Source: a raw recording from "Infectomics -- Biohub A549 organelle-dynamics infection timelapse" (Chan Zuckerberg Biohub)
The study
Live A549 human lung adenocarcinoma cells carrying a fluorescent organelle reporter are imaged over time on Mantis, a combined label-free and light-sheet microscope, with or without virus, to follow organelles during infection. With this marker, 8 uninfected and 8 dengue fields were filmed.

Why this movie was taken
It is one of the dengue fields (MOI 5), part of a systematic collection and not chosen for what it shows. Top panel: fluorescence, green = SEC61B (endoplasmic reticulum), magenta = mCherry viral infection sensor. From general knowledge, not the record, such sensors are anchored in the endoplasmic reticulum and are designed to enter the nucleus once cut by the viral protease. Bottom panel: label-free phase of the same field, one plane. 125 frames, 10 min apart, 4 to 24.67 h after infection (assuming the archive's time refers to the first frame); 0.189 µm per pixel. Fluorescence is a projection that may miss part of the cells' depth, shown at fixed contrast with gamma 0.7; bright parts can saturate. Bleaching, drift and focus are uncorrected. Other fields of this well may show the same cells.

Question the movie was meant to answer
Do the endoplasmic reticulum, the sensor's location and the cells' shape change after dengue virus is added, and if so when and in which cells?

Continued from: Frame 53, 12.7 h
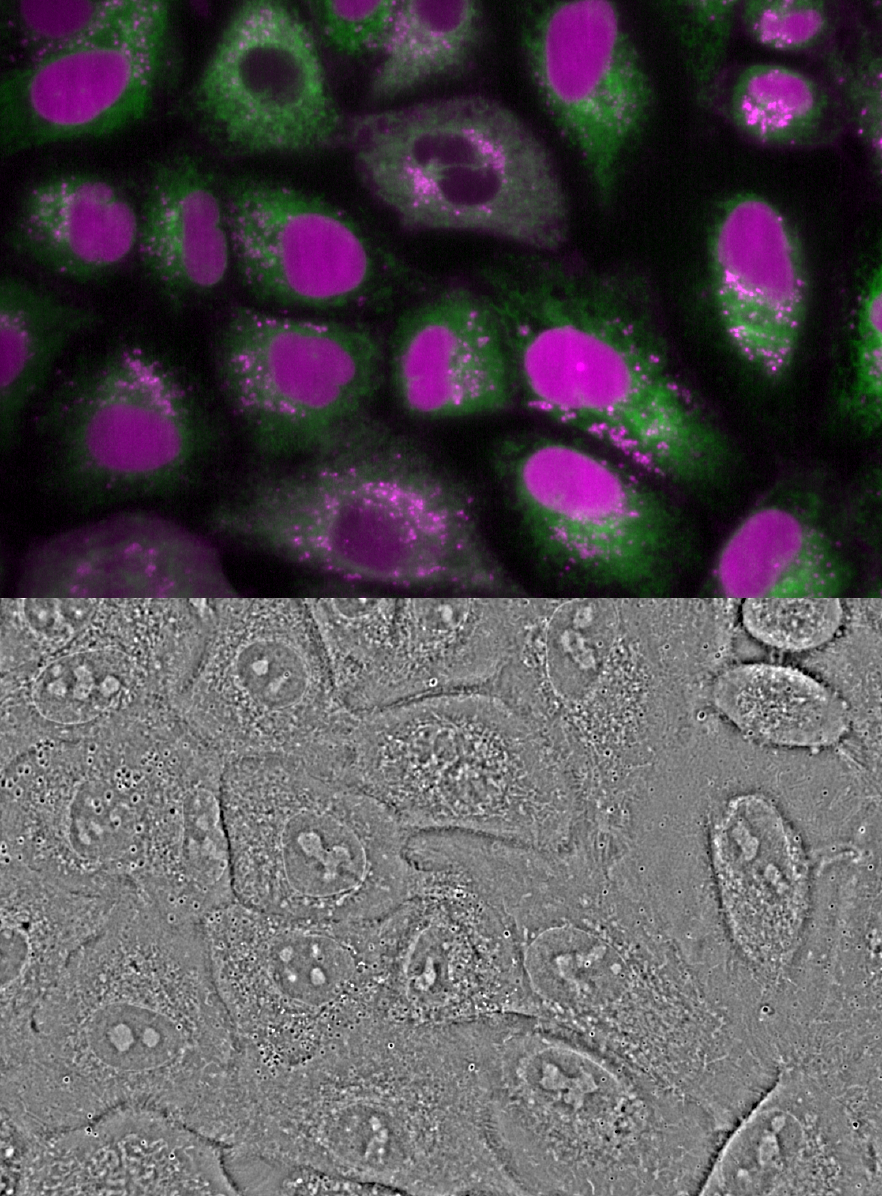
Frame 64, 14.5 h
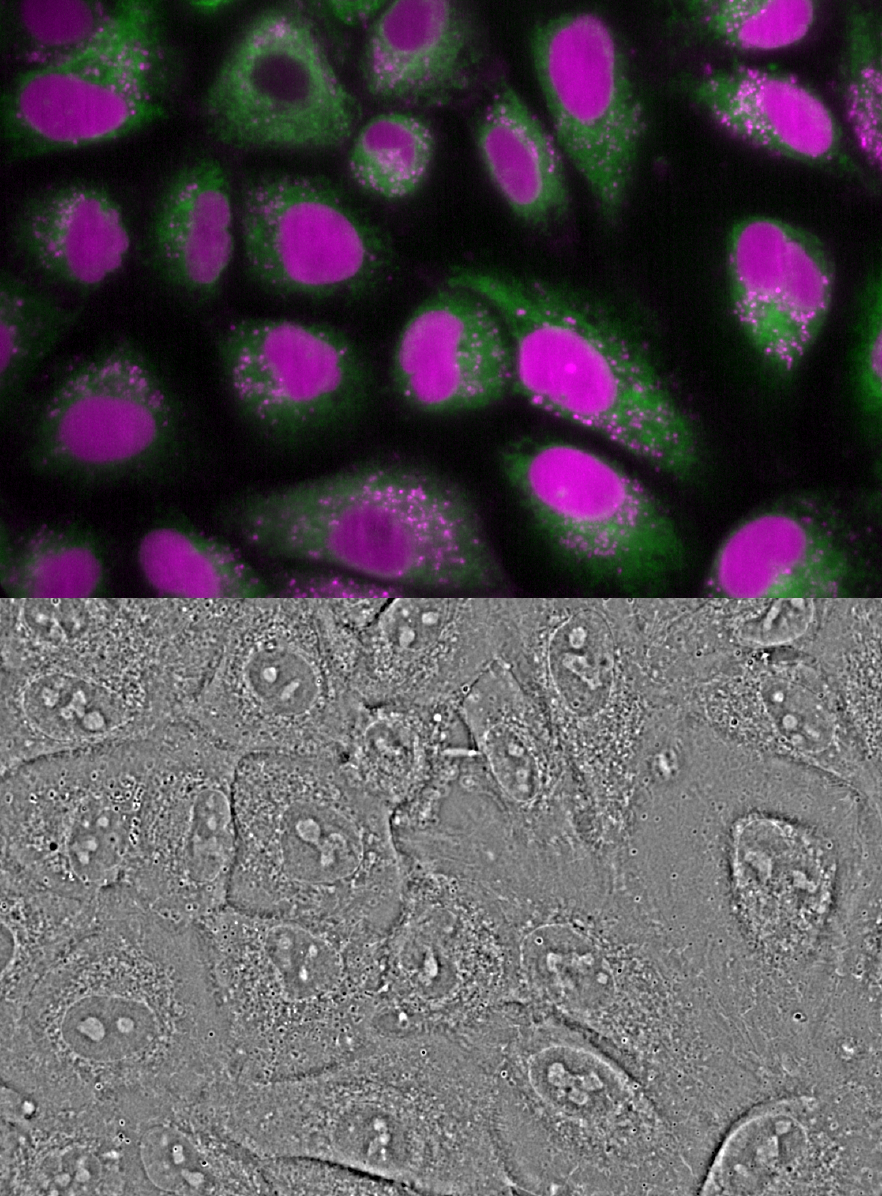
The upper-centre and bottom-left cells complete division, confirming both mitotic readings. The upper-centre cell rounds by 13.0 h and is two daughters by 13.3 h. Their brief surface blebs vanish as they respread, fitting cortical pressure release during cytokinesis rather than apoptosis. A thin intercellular bridge persists to 14.5 h, so abscission is probably unfinished. The bottom-left daughters also flatten and regain nucleoli.

Both upper-centre daughter nuclei fill with sensor by 13.7 h, exceed their mother's modest pre-mitotic level and hold it to 14.5 h. Mixing during open mitosis cannot easily explain that by itself: daughter nuclei in an uninfected field start with much less sensor and darken within two to three hours. Newly cleaved mCherry, with cleavage already under way in the mother, is the better reading, so division disturbs the readout briefly rather than hiding it.

The non-dividing bottom-centre nucleus gains clearly, about half again since 12 h, a cleaner candidate for late cleavage. The SEC61B-rich cell near the top left stays dark but carries little visible sensor, making it a weak negative control.

Dense SEC61B beside the large central nucleus loosens again, while the right-hand cell keeps a compact patch beside its newly folded nucleus. Neither yet establishes virus-induced ER remodelling.

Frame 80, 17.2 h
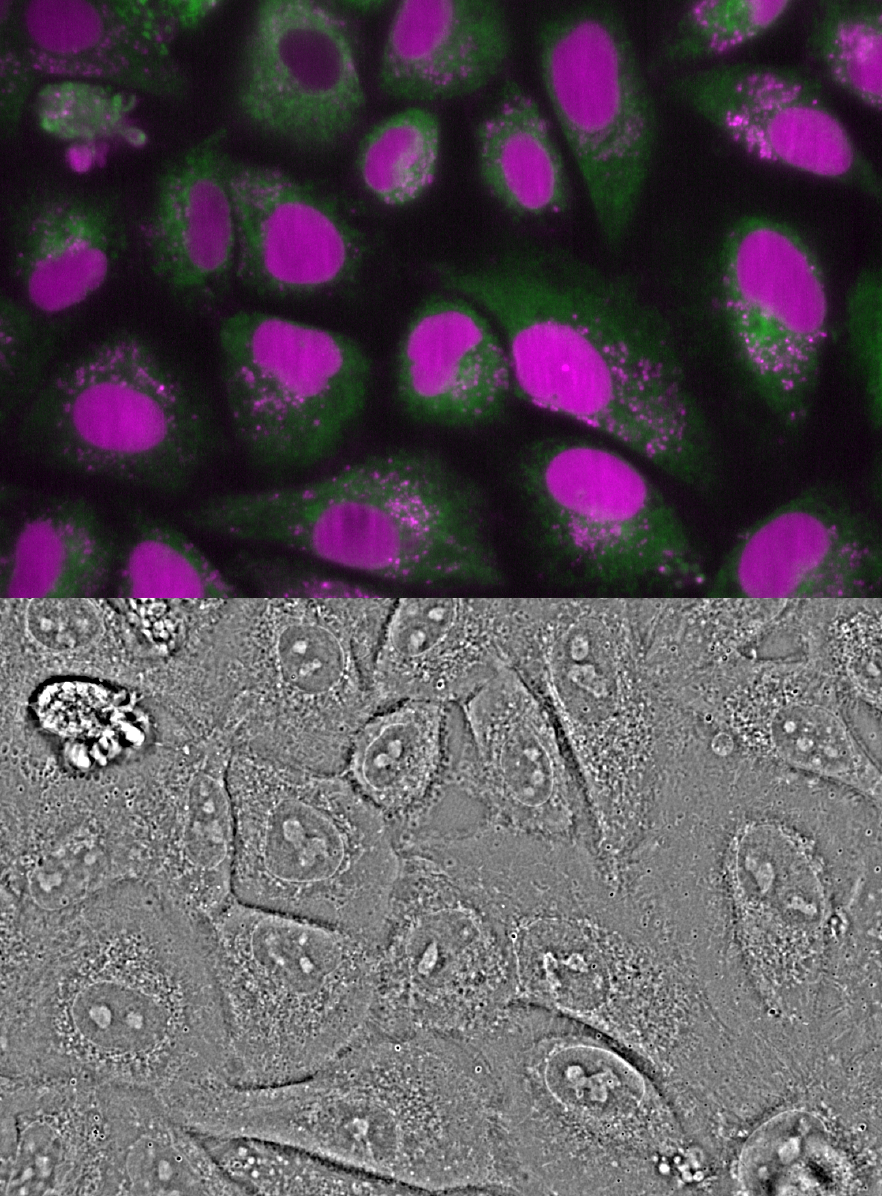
The first clear cell death strikes the left-edge cell, the earliest in this field to gain nuclear sensor, now lying beside the sensor-poor, SEC61B-rich cell. It is spread with intact nucleoli at 15.5 h, and ten minutes later it is a contracted mass of blebs with a shrunken nucleus that still holds sensor. Between 15.7 and 16.3 h a smaller SEC61B-bearing body separates from its upper side, so that body is a fragment of the same cell. By 17.2 h the corpse is compact, with protruding vesicles, SEC61B-bearing membranes and a sensor-filled lobe that is probably nuclear remains. Such fast collapse into lobes suggests apoptosis, probably caspase-driven, rather than mitosis. Virus could be the trigger, since the longest-marked cell dies first, but neighbours with equally or more sensor-rich nuclei stay spread, so nuclear sensor alone does not predict death.

The non-dividing bottom-centre nucleus keeps gaining sensor to about 15.5 h and then holds, supporting late cleavage there. The SEC61B-rich cell's nucleus has begun to climb from a very low level, so even this late cell is responding. The right-hand nucleus unfolds by about 15.3 h while its SEC61B patch persists, so the two are not tightly linked. The upper-centre daughters' bridge is no longer visible, suggesting abscission.

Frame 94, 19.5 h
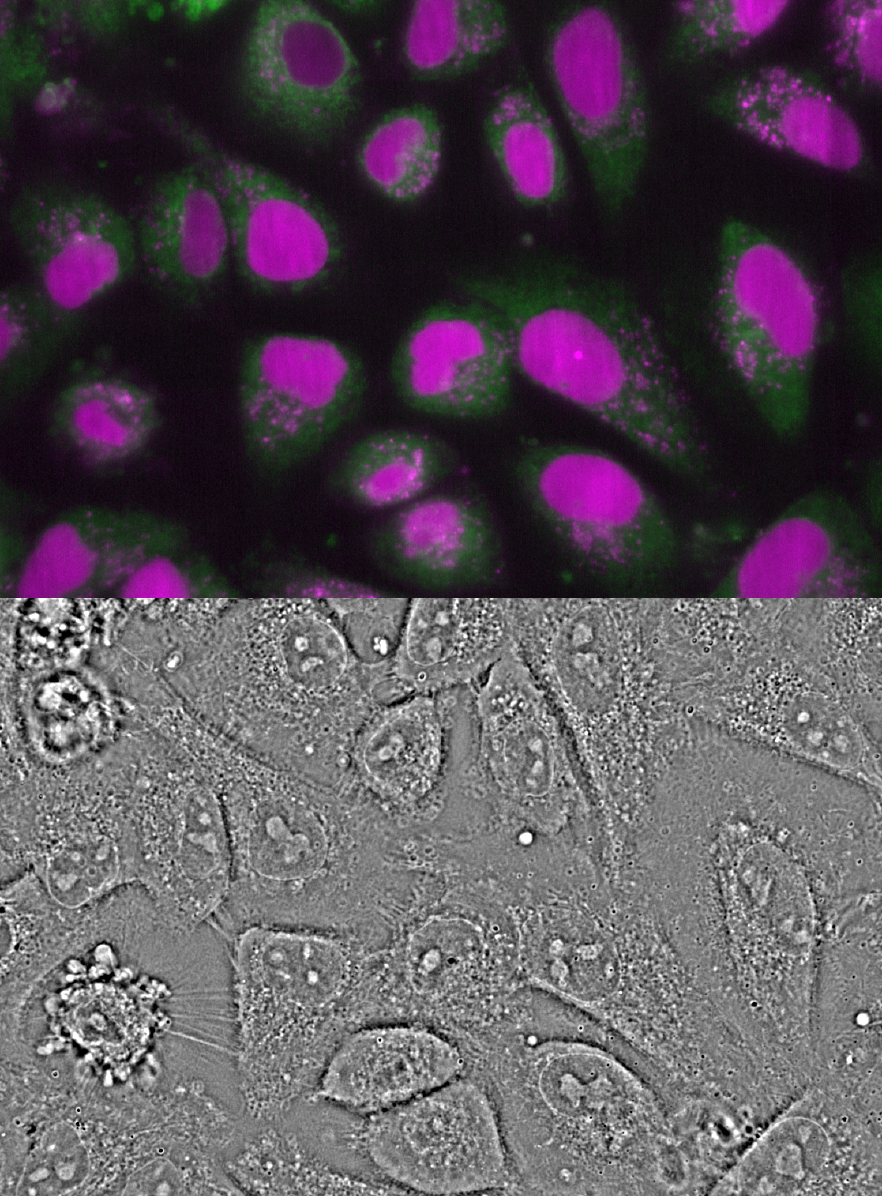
Two more cells collapse. The sensor-bearing cell at the top-left corner, next to the first corpse, is spread at 18.2 h and a blebbed mass by 18.3 h. The lower-left cell with two prominent nucleoli, whose nuclear sensor had been rising since about 10 h, is spread and normal at 19.3 h. By 19.5 h it is a contracted body ringed with blebs, tethered by retraction fibres, its nucleus shrunken and still holding sensor. Abrupt actomyosin contraction with nuclear shrinkage suggests apoptosis, probably caspase-driven. Late viral stress is plausible, but equally bright neighbours remain spread. The first corpse still holds SEC61B and two sensor-filled lobes at 19.3 h; its fainter signal at 19.5 h is not evidence of leakage, because it swings between successive frames, probably as the loose body moves in and out of the imaged depth.

The bottom-centre cell divides: its nuclear sensor disperses by 17.5 h, it is round by 17.8 h and pinches into two blebbing daughters at 18.2 h, whose nuclei refill by 18.7 h. Infection signal again does not block division.

The SEC61B-rich top-left cell's nucleus keeps climbing, a late but steady riser. The right-hand cell's SEC61B patch loosens, so it was not lasting ER remodelling.

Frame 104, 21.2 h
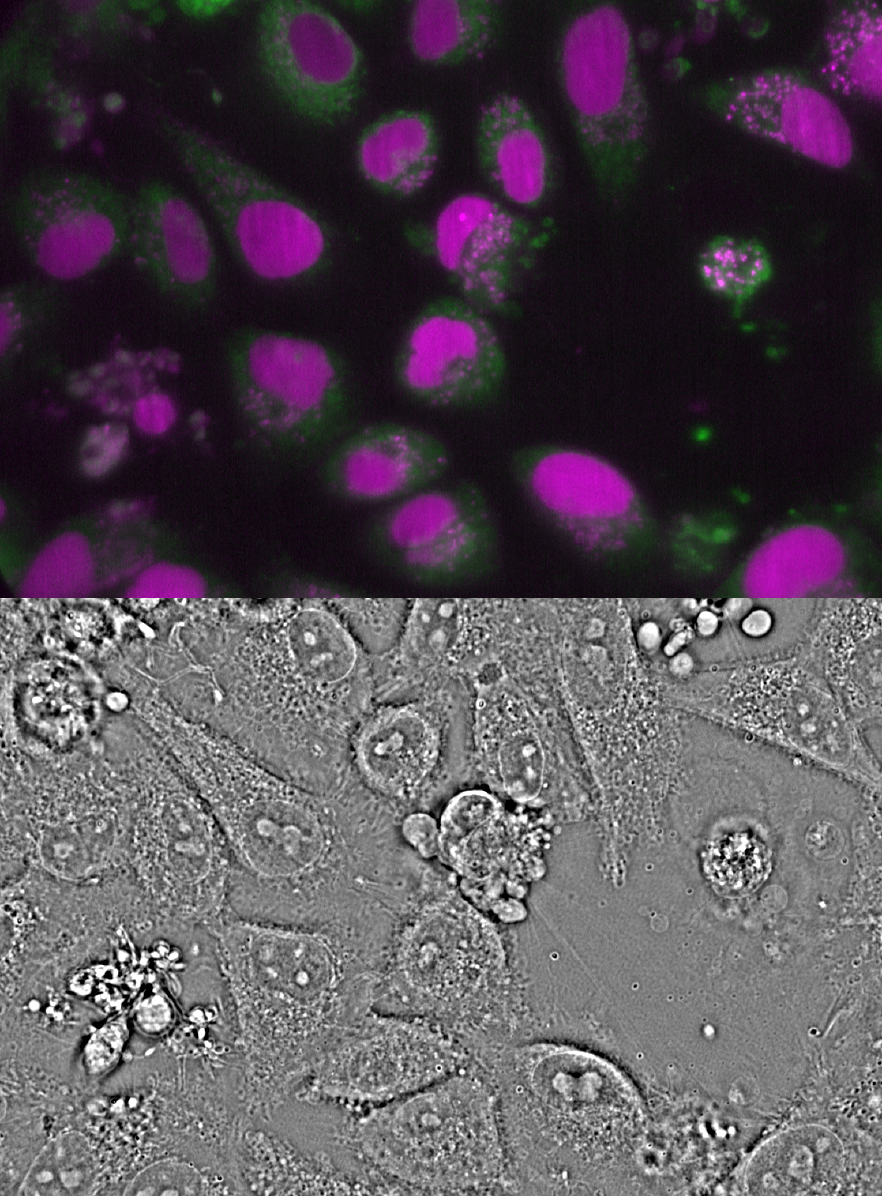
Death is now spreading among the sensor-rich cells. The right-hand cell, the narrow one from the broad, thin area, begins retracting at 19.8 h and blebs by 20.0 h, and its sensor-filled nucleus becomes lobed by 20.3 h, a sequence that strongly suggests apoptosis, probably with caspase-driven contraction and nuclear breakup. At 21.0 h diffuse sensor fills pale, swollen blebs, and by 21.2 h it is gone while the puncta persist. Secondary necrosis fits: a leaking membrane would lose soluble sensor but keep vesicle-held sensor.

The large central cell, among the first to show a progressive nuclear rise and one of the brightest since, is still spread at 21.0 h, but by 21.2 h it has contracted toward its upper-left side and blebbed. A bright nuclear spot confirms its identity, and its nucleus still holds sensor. Its ER shows no clear collapse beforehand, so the commitment to die was not visible here.

The lower-left dead cell extends vesicle-bearing branches around a sensor-filled sphere. These deaths strengthen the link between nuclear sensor and late death. Three uninfected fields carrying the sensor and imaged the same way show no dying cells or only a few, so imaging or sensor stress alone is an unlikely cause, although equally bright neighbours here survive.

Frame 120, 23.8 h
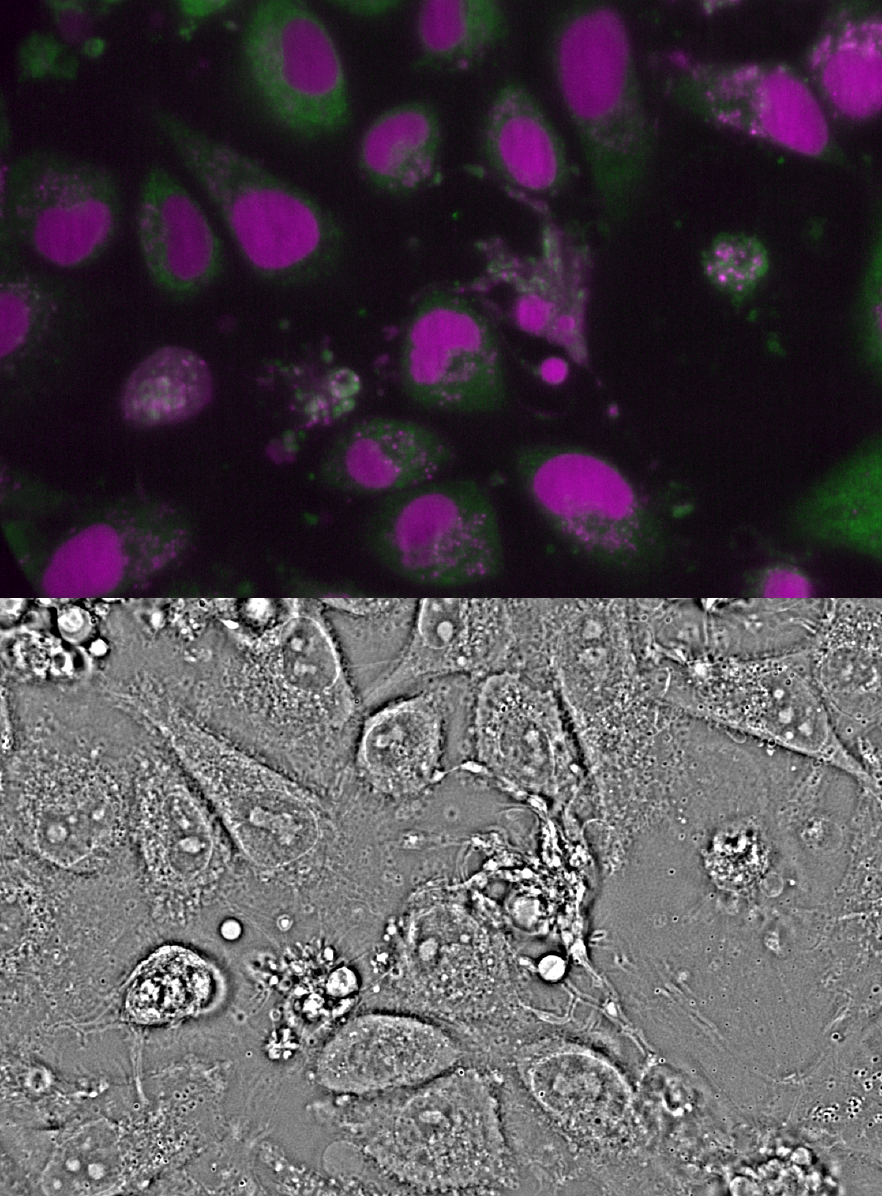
Death keeps spreading, but the dying cells take different routes. The sensor-rich cell between the lower-left corpse and the central cluster is spread at 22.7 h, yet by 23.0 h it has contracted, blebbed and shrunk its nucleus. By 23.3 h its soluble mCherry is gone while puncta and SEC61B-bearing vesicles remain, suggesting apoptosis with rapid membrane leakage. At the lower right, another sensor-rich cell, a candidate for cleavage since about 8 h, has contracted into a granular body by 23.7 h around a compact nucleus that still holds sensor, and is probably dying too.

The large central cell's nucleus collapses into compact sensor-filled bodies by 22.0 h, then beaded processes extend from the corpse, resembling the apoptopodia that disperse fragments in other apoptotic cells.

The lower-left dead cell draws its vesicle-bearing branches back into one smooth body by 22.5 h. Its sensor-filled sphere then empties into that body by about 23.2 h, probably through rupture of nuclear material inside a still-sealed membrane. Its ability to pull the branches back shows that some contractile machinery still works after collapse. Many bright-nucleus neighbours stay spread with nucleoli intact.

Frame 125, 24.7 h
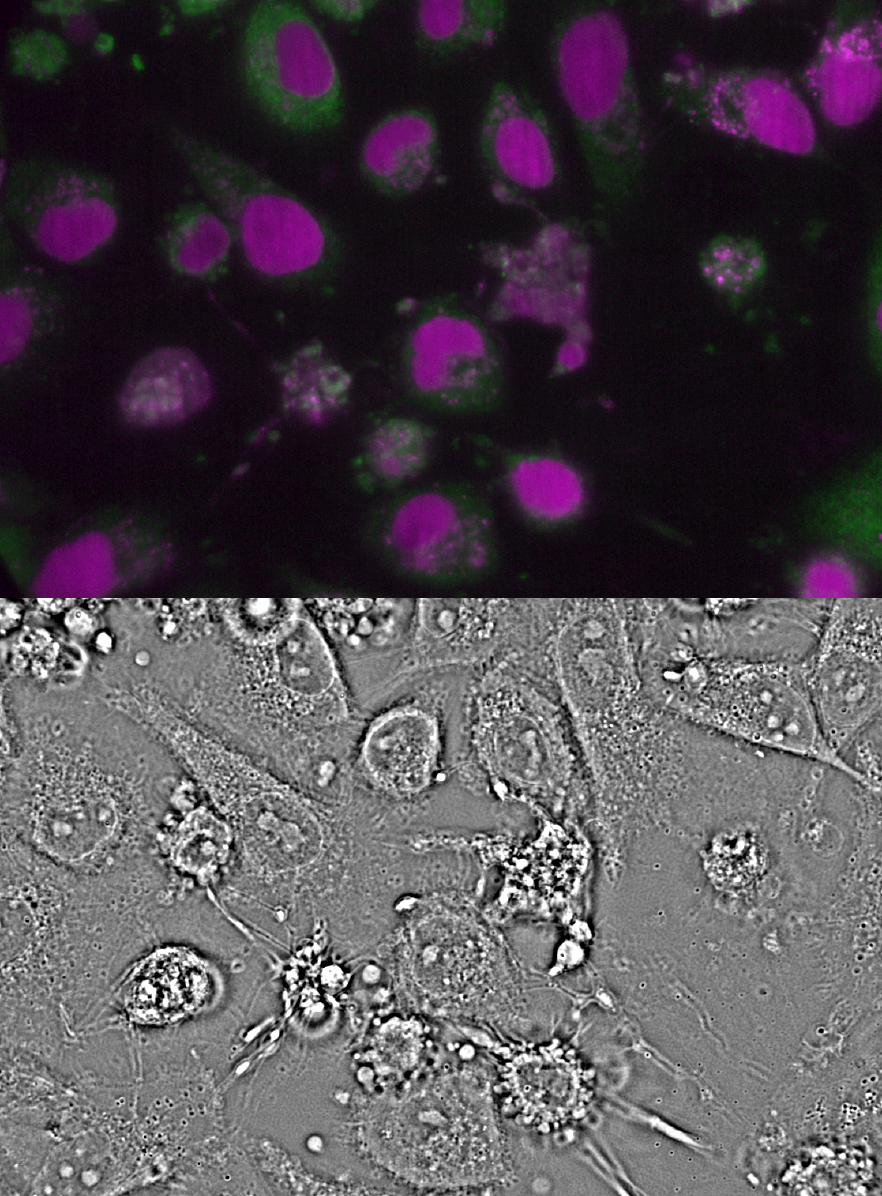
Death accelerates to three more cells in under an hour, and they lose compartment integrity at different rates. The upper cell of the lower-centre pair, a daughter of the bottom-centre cell, is spread at 24.0 h. By 24.2 h it is blebbed with a shrunken, still sensor-bearing nucleus, and that sensor fades to nothing distinct by 24.5 h, so nuclear and probably plasma membranes leak within about 20 to 30 minutes. The narrow left-hand cell rounds by 24.2 h and blebs by 24.3 h, yet its shrunken nucleus still holds sensor. The bright-nucleus cell right of the pair is the lower-centre cell, which began its sensor rise alongside the large central cell but outlived it by about three hours. It retracts from 24.3 h onto retraction fibres and blebs; its compact, sensor-filled nucleus argues against mitosis, which disperses this signal. Apoptosis remains likely.

The large central corpse's main nuclear body empties into its cytoplasm by 24.3 h. The lower-left cell stays rounded, without recovery.

The narrow cell's nucleus was dimmer than its surviving neighbour's, so sensor level does not set death order. Overall, nuclear sensor rises from about 7 h in the first cells, cells collapse from 15.7 h, and no consistent ER remodelling precedes collapse. Nuclei in three uninfected fields stay dark to 24.7 h with few deaths, which supports infection as the cause of both.

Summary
These A549 cells build and divide normally while dengue, if it has entered, should be using their ER to translate its polyprotein. The sensor should report the viral protease by releasing mCherry into the nucleus. At 4.0 h the ER is lacy, nuclei are intact, and sensor lies mainly around the nucleus, in bright puncta and a weaker haze. Through 6.3 h cells move vesicles and fold and unfold nuclei, probably under cytoskeletal load, and only the left-edge cell's nucleus brightens.

Nuclear sensor then rises unevenly. It starts in several nuclei at about 7 h, is widespread by 10.7 h and present in nearly all nuclei by 19.5 h. The latest riser, the SEC61B-rich cell near the top left, climbs from about 14 h to 24.7 h. Cells still divide at about 7.5–8, 12–13 and 18 h, with sensor dispersing at mitosis and refilling daughter nuclei.

From 15.7 h cells contract and bleb, increasingly after 20 h. Apoptosis followed by membrane leakage is likely. Many bright-nucleus cells remain spread at 24.7 h.

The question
Yes for the sensor and for cell shape; no clear change for ER structure. The 6.3, 12.7 and 19.5 h frames show mCherry moving into a strong nuclear pool, at different times in different cells. The large central cell, followed without division, is the best case: its nuclear level roughly triples between 6.3 and 14.5 h. In three uninfected fields the nuclei stay dark to 24.7 h, while a second dengue field of the same well shows the same rise, so bleaching, focus and normal sensor turnover do not explain it. Shape changes in a subset: first the left-edge cell at 15.7 h, also the first to gain nuclear sensor, then the top-left-corner cell at 18.3 h, the lower-left cell at 19.5 h and several more by 24.7 h. Uninfected fields show no dying cells or only a few. Tracked cells collapse after their nuclear rise, but neither sensor level nor onset fixes the order: the lower-centre cell rose with the central cell and outlived it by about three hours. The ER shows no consistent remodelling before collapse; fine viral membranes would be unresolved. Dengue is the likely cause, though the comparison rests on one well of each kind and no cell was stained for virus.

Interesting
SEC61B signal falls steadily between 4.0 and 24.7 h while nuclear mCherry rises. Uninfected fields dim too, to roughly a fifth to a third of their starting level for the brightest ER, so bleaching probably explains most of it. The dengue fields end lower, near a sixth, partly because cells die; reduced host translation or ER turnover in infected cells is possible. I am confident of the shared dimming, unsure of the extra loss. SEC61B immunoblots at matched times would test it.

Both daughters of the upper-centre cell filled with sensor by 13.7 h and kept gaining to 17.2 h. Their mother's nucleus had already begun to brighten by 12.2 h, and daughters in an uninfected field take up a little sensor and darken again within two to three hours. Cleavage that started before mitosis is therefore likelier than passive mixing. A cleavage-resistant sensor would test it.

Dying cells lose nuclear mCherry at different speeds: the upper lower-centre cell within about 20 to 30 minutes of blebbing at 24.2 h, while the lower-left corpse withdrew its branches and rounded by 22.5 h before its nuclear body emptied. Apoptosis with variable secondary necrosis, or a separate lytic route, could explain this; I am moderately sure the routes differ. Live caspase-3 and membrane-permeability dyes, caspase inhibitors and viral antigen staining would test it.

